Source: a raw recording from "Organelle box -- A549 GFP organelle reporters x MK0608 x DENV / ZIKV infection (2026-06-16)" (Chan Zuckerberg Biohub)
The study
Live A549 human lung adenocarcinoma cells, each well with one GFP organelle marker and one mCherry virus reporter, are filmed with or without dengue or Zika virus, and with MK-0608 (a chemical inhibitor of viral genome replication) or its solvent DMSO.

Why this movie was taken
It is one of 16 fields of well D3 (dengue virus plus MK-0608, 30 µM); fields may overlap and are not independent replicates. Other wells with this marker are uninfected with DMSO or drug, and infected with DMSO. Top left: GFP-G3BP1, a stress granule marker (maximum projection, perhaps not the whole cell depth). Top right: label-free phase, one plane. Bottom left: mCherry pAL40, a dengue infection sensor; from general knowledge, not the record, such sensors are anchored in the endoplasmic reticulum and move into the nucleus once cut by the viral protease. Bottom right: merge, GFP green, mCherry magenta. Spinning-disk confocal; 0.353 µm per pixel. Four frames, at 0, 6, 12 and 18 h after the first; filming began a few hours after virus was added, dose not given. Cells can move, divide or detach unseen between frames. Fluorescence has gamma 0.7 and fixed contrast, and can saturate; bleaching, drift and focus are uncorrected. The field was not chosen for what it shows.

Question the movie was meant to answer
In virus-exposed, drug-treated cells, do the distributions of G3BP1 and of the sensor change over 18 h, and in which cells?

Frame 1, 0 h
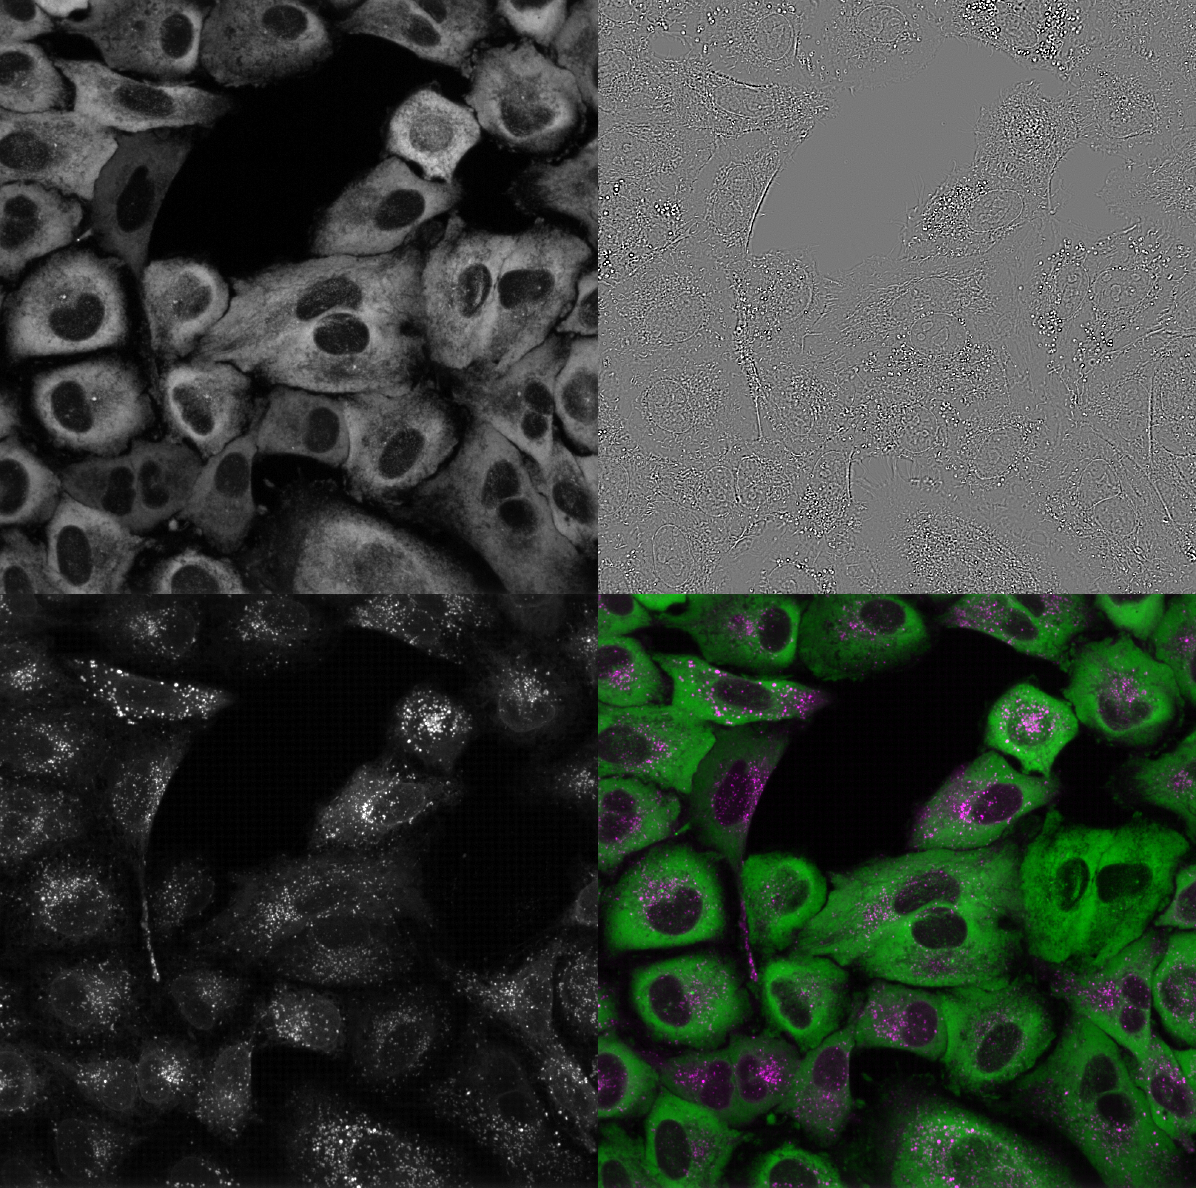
These A549 lung cells carry two readouts of the contest between dengue virus and its host. G3BP1 is an RNA-binding protein that normally stays dispersed in the cytoplasm; when stress stalls translation, it condenses with untranslated mRNA into stress granules, a response that dengue and other flaviviruses are reported to suppress in other work [PMC6613768]. The pAL40 sensor should be held at the ER until the viral protease, made from translated viral RNA, cuts it and lets mCherry enter the nucleus. MK-0608 blocks genome copying rather than the protease, so incoming RNA could still yield a little protease, but amplification should fail.

A few hours after virus addition, the cells show neither response clearly. G3BP1 fills the cytoplasm and is largely excluded from nuclei, at levels that vary between cells; a few cells have one or two small juxtanuclear spots, too sparse to call a stress response. The sensor is in two pools. A faint cytoplasmic haze with a thin rim around many nuclei fits uncut sensor in the ER and nuclear envelope, and the median nucleus is no brighter than its cytoplasm. Much brighter puncta, often clustered beside the nucleus, are probably sensor in lysosomes, where mCherry keeps its fluorescence [PMC3931630], or aggregates. Cells spread around open gaps, several with two nuclei. This baseline cannot distinguish uninfected cells from early or blocked infection.

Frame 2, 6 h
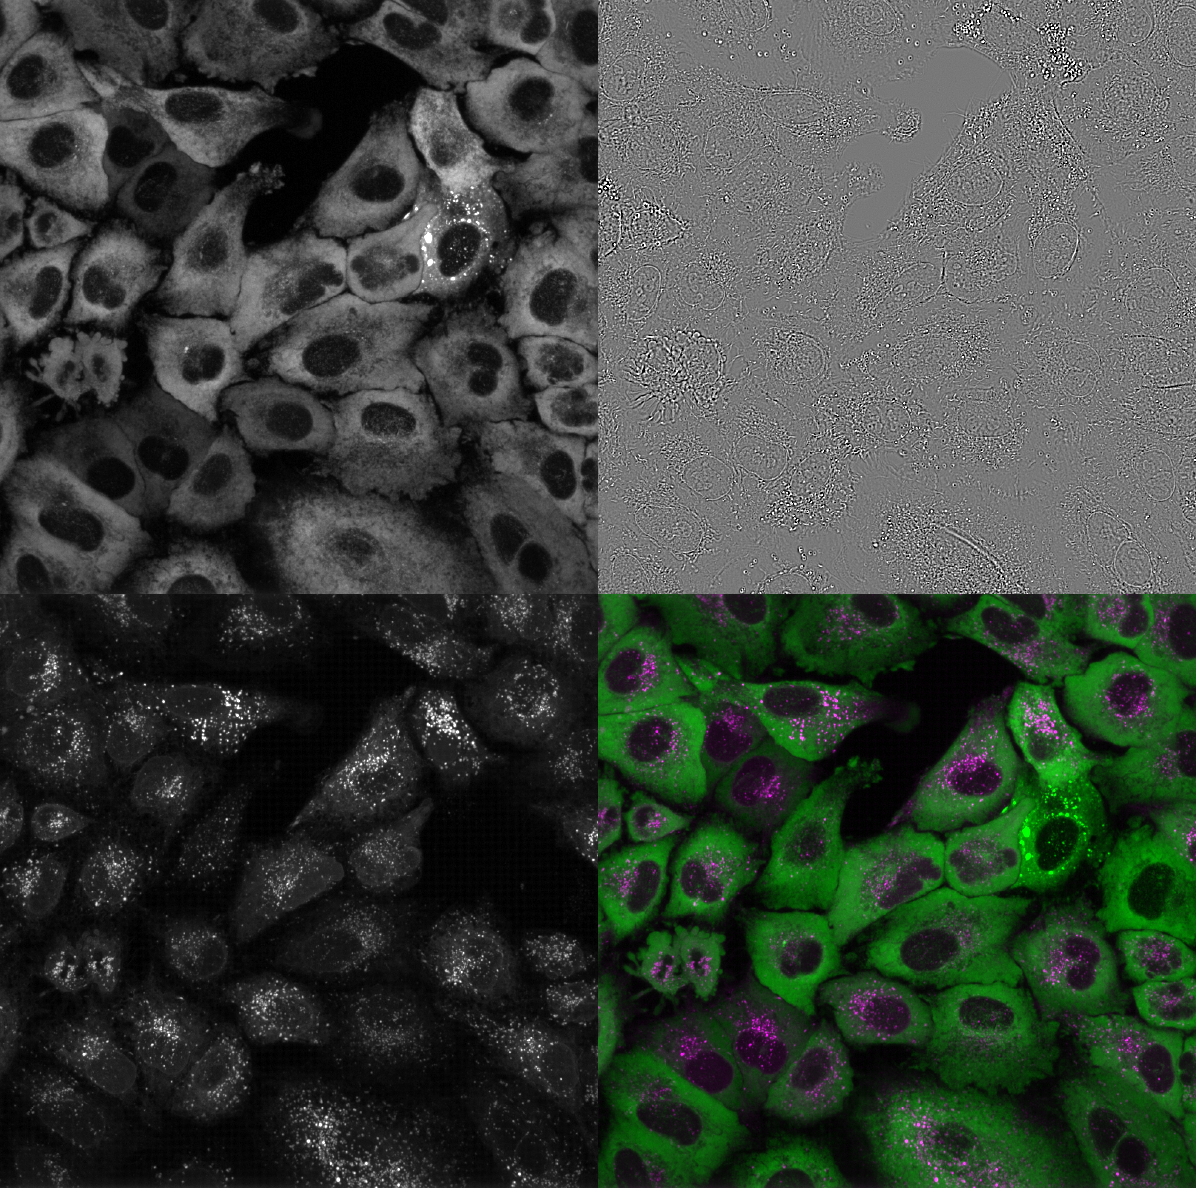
One cell out of dozens now has a strong stress-granule-like response: beside the shrinking gap, its G3BP1 has left the diffuse pool for many bright foci around the nucleus and through the cytoplasm, the largest bunched along one edge. Stalled translation could drive this, perhaps through PKR sensing viral RNA, but so could virus-independent stress or very high G3BP1 expression. This cell has almost no detectable sensor, so it cannot report protease activity. It may come from the sensor-poor pair of nuclei nearby at 0 h, though six hours is too long to be sure.

Elsewhere G3BP1 stays dispersed apart from occasional small spots, and the sensor remains in perinuclear puncta with no clear nuclear entry. That fits blocked replication, but also no infection or too little time. The population otherwise looks active: cells have spread into the gap, and one blebbing pair, probably late in division, has shared its sensor puncta between both halves.

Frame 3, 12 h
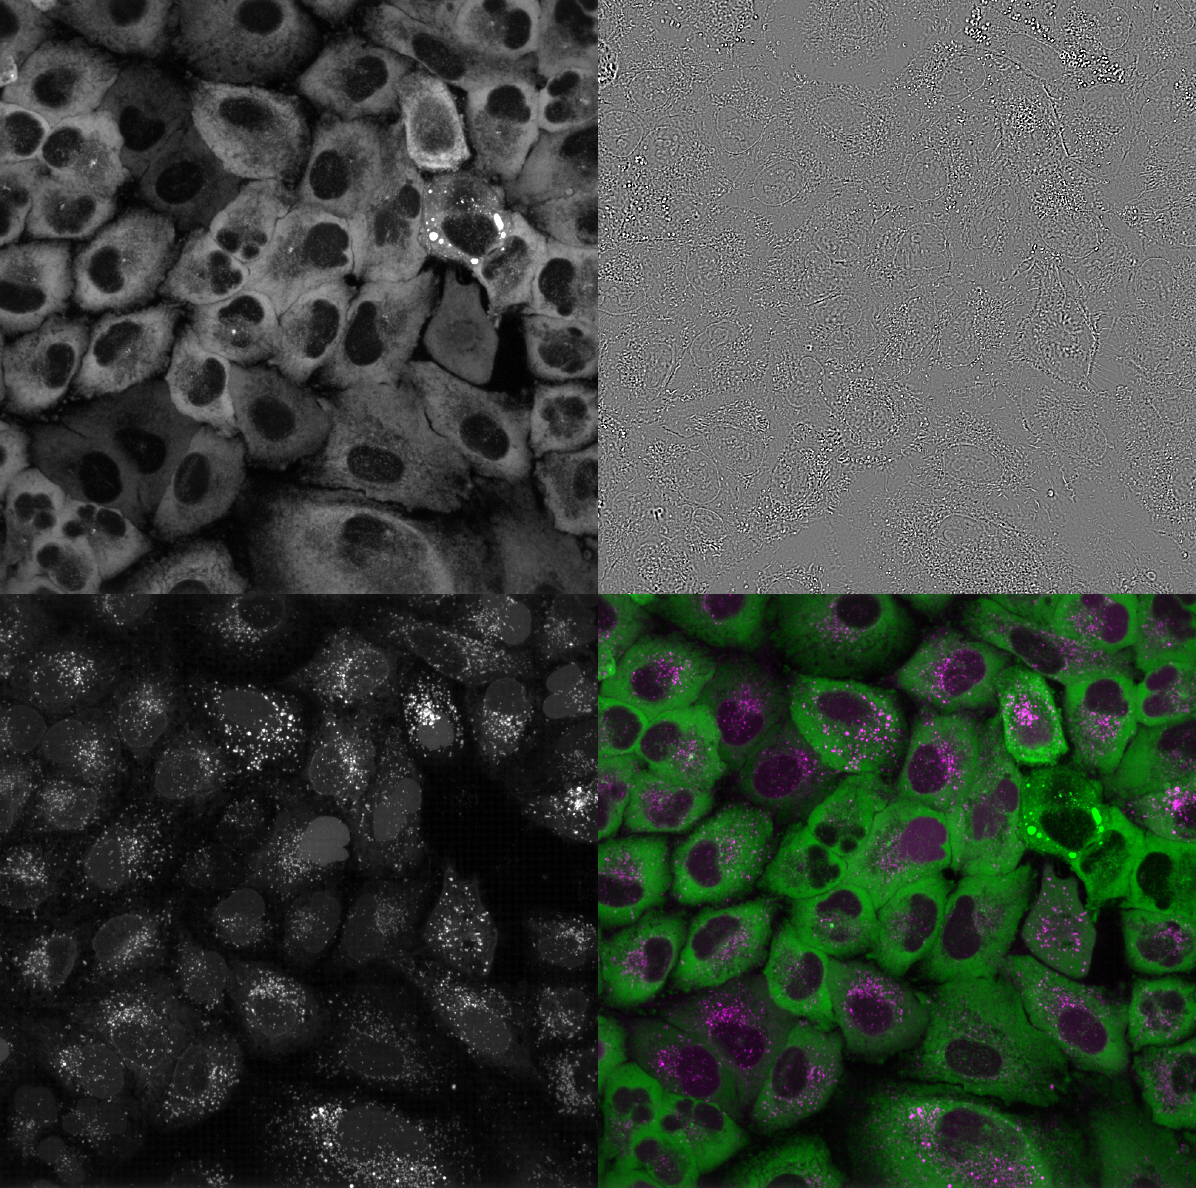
A subset of cells has begun to move the sensor into the nucleus, the first clear sign here of viral protease activity. In one cell at the centre, probably the lobed-nucleus cell there at 6 h, diffuse mCherry now fills the nucleus well above the surrounding cytoplasm, at roughly twice its 6 h level. A puncta-rich cell beside the old upper gap is nearly as bright. The central cell's neighbour, a cell at the upper edge and several others show fainter filling, while many nuclei remain dim; about one measured nucleus in seven exceeds its cytoplasm 2.5-fold. Uninfected fields examined, with solvent or drug, do not show this, although their cells divide, so host cleavage or nuclear capture at division is unlikely. Protease made from incoming RNA or from incompletely blocked replication fits better. Puncta persist in filled cells and also occur without virus, so they are probably a pool the protease cannot reach.

The clearest nuclear-sensor cells keep G3BP1 dispersed. The granule-bearing cell, apparently the same one, still lacks detectable sensor, and its foci are fewer and larger, probably through fusion. Six-hour sampling cannot tell continuous stress from granules that dissolved and re-formed. Cells have closed most of the upper gap. In the lower gap one cell is probably in mitosis, with G3BP1 throughout, no nuclear void and scattered puncta.

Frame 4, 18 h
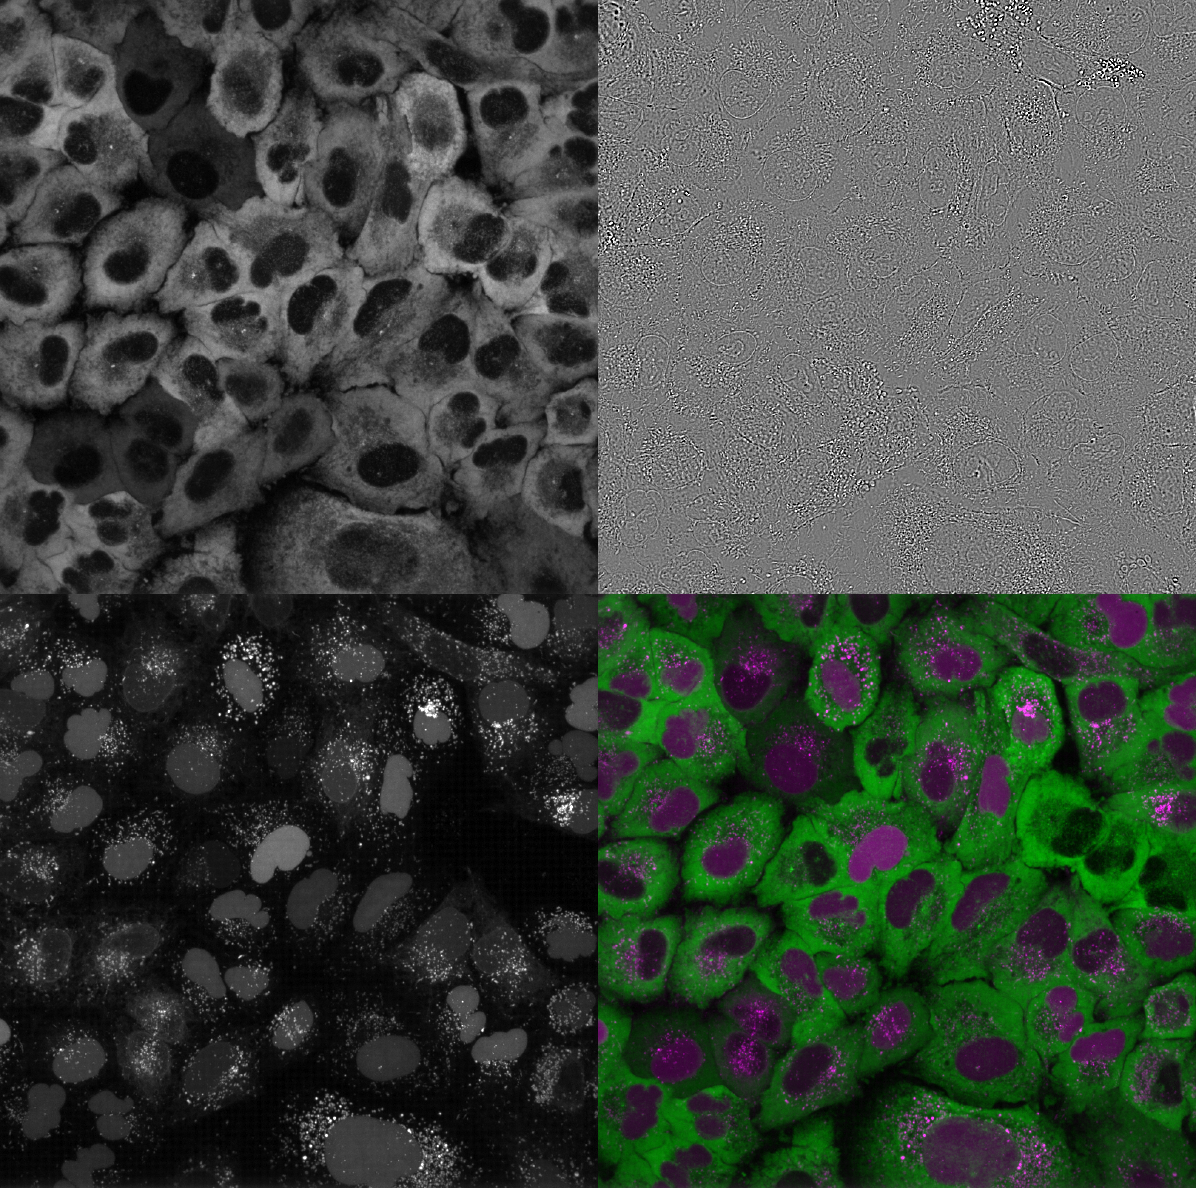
Sensor release has spread from a few cells to most of the field. Diffuse mCherry now stands clearly above the cytoplasm in about three quarters of measured nuclei, most strongly in the central lobed-nucleus cell, while the faint ER-like haze fades. That exchange is what cutting an ER-anchored sensor should produce. The bright puncta persist, so they are probably a separate, inaccessible pool. Uninfected fields examined, with or without drug, show neither the nuclear rise nor the loss of haze, so viral protease is the best explanation, made despite MK-0608 from incoming RNA or through incomplete block. The infected fields examined without drug fill earlier and more completely, with nuclei typically 11 to 17 times their cytoplasm at this time against about 2 here, so the drug probably slows the rise rather than preventing it.

Some nuclei stay dim, including those of two cells where the lower gap was. They are probably daughters of the mitotic-looking cell there at 12 h, which argues against division alone loading nuclei.

G3BP1 remains dispersed in sensor-positive cells, showing neither a stress response nor proof of viral suppression. Two sensor-poor cells now lie where the granule-bearing cell and its neighbour were, and both have diffuse G3BP1 at ordinary levels. If one is the same cell, its large foci dissolved, as reversible stress granules do, which speaks against condensation forced by overexpression.

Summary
These A549 cells report two events: G3BP1 condensing into stress granules when translation stalls, and the dengue sensor entering the nucleus once cut, presumably by viral protease. At 0 h G3BP1 was dispersed in the cytoplasm, and the sensor sat in a faint ER-like haze with nuclear rims and in bright perinuclear puncta. At 6 h one sensor-poor cell gathered G3BP1 into many granule-like foci. By 12 h what appears to be the same cell held fewer, larger foci, and by 18 h they were gone, favouring a reversible stress response.

The sensor changed far more broadly. At 12 h it clearly filled a lobed nucleus near the centre and a puncta-rich cell, with fainter filling elsewhere. By 18 h about three quarters of measured nuclei clearly outshone their cytoplasm and the haze had faded. The puncta persisted, as they do in uninfected cells, so they are probably a pool the protease cannot reach. Meanwhile cells spread into and closed most gaps, so the population stayed motile despite virus and drug.

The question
The sensor's distribution changes in most cells: nuclei are dim at 0 and 6 h, begin filling at 12 h, and are widely but unequally filled at 18 h, with some still dim. G3BP1 changes strongly in only one cell, at 6 and 12 h, and recovers by 18 h; occasional small spots appear elsewhere. That cell lacks detectable sensor, so its infection state is unknown.

Comparison fields settle part of the cause. Two uninfected fields, one with solvent and one with drug, show no comparable filling over 18 h, so it depends on virus and is probably viral cleavage; a similar ER-anchored sensor entered nuclei from about 8 h after dengue infection and did not in mock-infected cells [PMC9640912]. In two infected fields without drug, nuclei were typically 7 to 15 times their cytoplasm at 12 h, against 1.4 and 1.8 in this field and a sister drug field, so MK-0608 probably delays and weakens sensor entry without abolishing it. Each condition is one well here, so independent replicates are still needed. Whether dengue suppresses granules remains open without an applied stress.

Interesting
1. The large cell at the lower edge, followed with reasonable confidence throughout, fills its single nucleus about fourfold between 6 and 18 h without evident division. Nuclear capture at mitosis is therefore probably not required, and uninfected cells divide without filling. Protease from incoming RNA or from residual replication could both explain filling under drug. A viral protease inhibitor, a cleavage-resistant sensor and viral RNA counts per cell would separate these.

2. Multilobed or clustered nuclei are common at every time and also in the uninfected fields, so neither virus nor drug is needed for them; they are probably a feature of this cell line or of crowding. They fill with sensor as rounder nuclei do. Counting lobes with a DNA or lamin marker across all four conditions would test for a smaller effect.

3. The granule response stayed confined to one cell here, suggesting a cell-intrinsic trigger. Granule-bearing cells also appear in the other infected fields examined, with or without drug, but not in the two uninfected ones, and some without drug have sensor-filled nuclei. Infection may therefore trigger granules in rare cells, perhaps through viral RNA sensed by PKR, though the numbers are small. Faster imaging with eIF3 or poly(A) RNA labelling, viral RNA detection and PKR knockout could test it.

